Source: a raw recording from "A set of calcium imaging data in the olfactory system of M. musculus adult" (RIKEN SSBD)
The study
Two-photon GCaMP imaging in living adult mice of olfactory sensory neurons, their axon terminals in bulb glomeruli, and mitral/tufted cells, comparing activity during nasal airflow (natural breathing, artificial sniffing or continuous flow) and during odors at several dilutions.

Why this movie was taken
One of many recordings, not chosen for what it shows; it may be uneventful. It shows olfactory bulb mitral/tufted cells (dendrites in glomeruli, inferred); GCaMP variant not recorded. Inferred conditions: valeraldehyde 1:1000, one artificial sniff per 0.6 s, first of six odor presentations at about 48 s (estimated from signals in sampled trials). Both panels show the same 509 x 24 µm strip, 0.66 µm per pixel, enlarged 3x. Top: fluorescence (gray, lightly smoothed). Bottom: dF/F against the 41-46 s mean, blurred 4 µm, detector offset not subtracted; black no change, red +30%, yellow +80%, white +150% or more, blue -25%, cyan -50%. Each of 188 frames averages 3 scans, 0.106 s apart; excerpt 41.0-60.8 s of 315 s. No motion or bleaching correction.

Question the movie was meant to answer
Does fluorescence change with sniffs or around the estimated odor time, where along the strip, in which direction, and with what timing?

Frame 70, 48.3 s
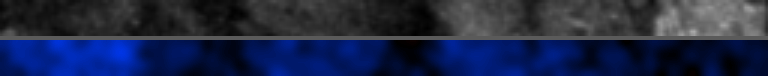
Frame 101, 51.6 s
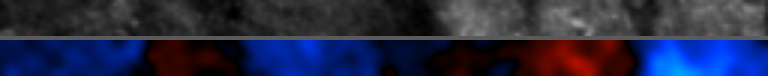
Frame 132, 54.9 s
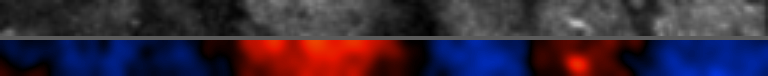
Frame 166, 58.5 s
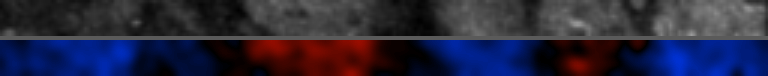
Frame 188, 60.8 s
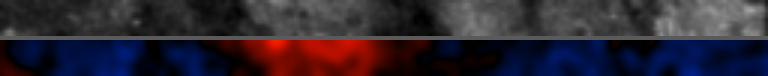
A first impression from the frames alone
Odor burst starts where the airflow trough was due, then sniff-locked activity resumes on the old phase. Seen: in the kymograph the last pre-odor peak is near 48.7 s, so the next is due near 49.3 s, but the burst begins near 48.95 s, in place of the expected trough. After the 50.8-51.9 s suppression, cycling resumes near 52.2 s and continues to 60.7 s close to the extrapolated pre-odor phase. Inference: the burst was not simply a larger copy of the airflow response. It may reflect odor arriving mid-cycle or a different delay from odor to firing, while the later enlarged cycles look like the same airflow response with more gain.

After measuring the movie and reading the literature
Odor burst leads airflow beat, which then returns
In one recording of a mouse smell-relay glomerulus, the first odor burst rose before the next airflow response was due and looked almost the same in a recording with continuous airflow, and the airflow beat that returned afterwards kept its old timing but was about twice as large, which most neighboring glomeruli did not do.

The decisive test, onset phase against valve and airflow records over all six odor presentations, cannot be run here. What follows is one presentation with pulsed airflow and one with continuous airflow.

Glomeruli of the olfactory bulb follow nasal airflow without added odor. Here six regions beat every 0.60 s, each at its own phase. Is the first odor response an enlarged beat, and what happens to the beat afterwards?

In the middle glomerulus the burst fills the expected trough: at 48.94 s the signal is 39 baseline SDs above prediction, and its half-rise leads the expected airflow half-rise by 165 ms. The reader compared an onset with a peak; the next upstroke was due near 49.0 s, and the first burst peak falls on the predicted one. Four of six regions clearly lead, one is marginal and one lags.

The continuous-flow movie has no clear 0.6 s beat, yet its middle-glomerulus burst, shifted by 0.09 s, explains 99% of the pulsed-flow burst. Two or three enlarged airflow cycles explain 59%. An odor-driven burst timed by delivery is therefore favored there. The evidence is weaker elsewhere: the enlarged-cycle fit is nearly as good in B, airflow adds to the fit in B and D, and C fits poorly. In six of six regions the burst comes 66-153 ms earlier with pulsed flow, from airflow mode or trial jitter.

After a suppression the beat in the middle glomerulus returns within 13 ms of its old phase from 52.5 s, with unchanged shape and 2.5 then 2.0 times the amplitude. Whether this is gain on mechanosensation or leftover odor taken in at each pulse is untested; published work attributes some post-odor transients to incomplete clearance.

This does not generalize. Only two of six regions keep their phase throughout, and only the middle one about doubles. A is delayed and E advanced by about 50 ms, recovering over seconds; D stays about 0.1 s early. Simulated fixed-phase signals do not reproduce these shifts.

Averaging three scans limits onset timing to about a frame, and the strip and excerpt show one slice of one trial. Averaging could blur the lead but should not create the phase shifts, since all regions share the frames. Clipping (6% of middle pixels) affects only the burst top.

Odor-evoked phase advance and rate change in mitral and tufted cells are known (PMC7378796), and odor phase shifts are credited to the probable source paper, which could not be opened. The seconds-long, glomerulus-specific after-effects are a modest lead; the main finding is ordinary.

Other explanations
(a) Delivery coincidence fixes this phase: both movies burst near 49.0 s on the trial clock. About 75%; compatible with the main explanation; untested. 
(b) Pulsed odor or bulb dynamics make the two burst peaks: about 0.57-0.62 s apart in A, B and M under continuous flow, 0.48-0.51 s under periodic flow. About 50%; no odor trace. 
(c) Enlarged airflow cycles alone: up to R2 0.79 in A but 0.59 in M, and cannot give M's rise at the trough unless the response also comes earlier with odor. About 10% for M; an earlier and larger airflow-gated odor response remains possible, notably in B and D. 
(d) Residual odor re-sampled at each sniff rather than gain: incomplete clearance is a published concern and M is the strongest burst responder; unchanged shape and phase and the intervening suppression argue weakly against. About 40%. 
(e) Artefact of motion, clipping or display: under 3%.

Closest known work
Nearest opened: PMC7378796 (by keyword): sniff-locked GCaMP signals; odor advances phase in mitral cells and changes rate in tufted cells. Same kind as D (advance) and M (amplitude). Differs: real breathing, and the passages read do not treat the seconds after odor. 
PMC12506969 (opened): reports Iwata 2017's odor phase shifts; Iwata itself not opened. 
PMC6597857 (opened): artificial inhalation; post-odor transients ascribed to incomplete clearance. 
PMC8059884 (opened): glomerulus-specific latencies and prolonged increases after odor offset, in glutamate signals. 
PMC5179112 (opened): mitral/tufted excitation depends on the respiratory phase of light input. 
PMC3610170 (opened): odor responses built from sniff-triggered transients. 
PMC6397952 (opened): odor onset set to exhalation by design. 
Left as possibly new: different phase and gain after-effects in neighboring glomeruli for seconds after a brief odor, in one trial.

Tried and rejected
Scaled airflow template: R2 0.00-0.19, 0.01-0.21 with free lag, but an unfair test; enlarged two-cycle version 0.34-0.79. Trend or fit bias as cause of the phase shifts: rejected. D shift due to its bright dendrite only: rejected, 3 of 3 sub-regions. Motion, duplicated frames, gamma, choice of part of M: no effect. Phase reset by the burst in M: not seen. Whole strip resuming on the old phase with more gain: rejected; 2 of 6 keep phase and only M about doubles. Third movie: refused.

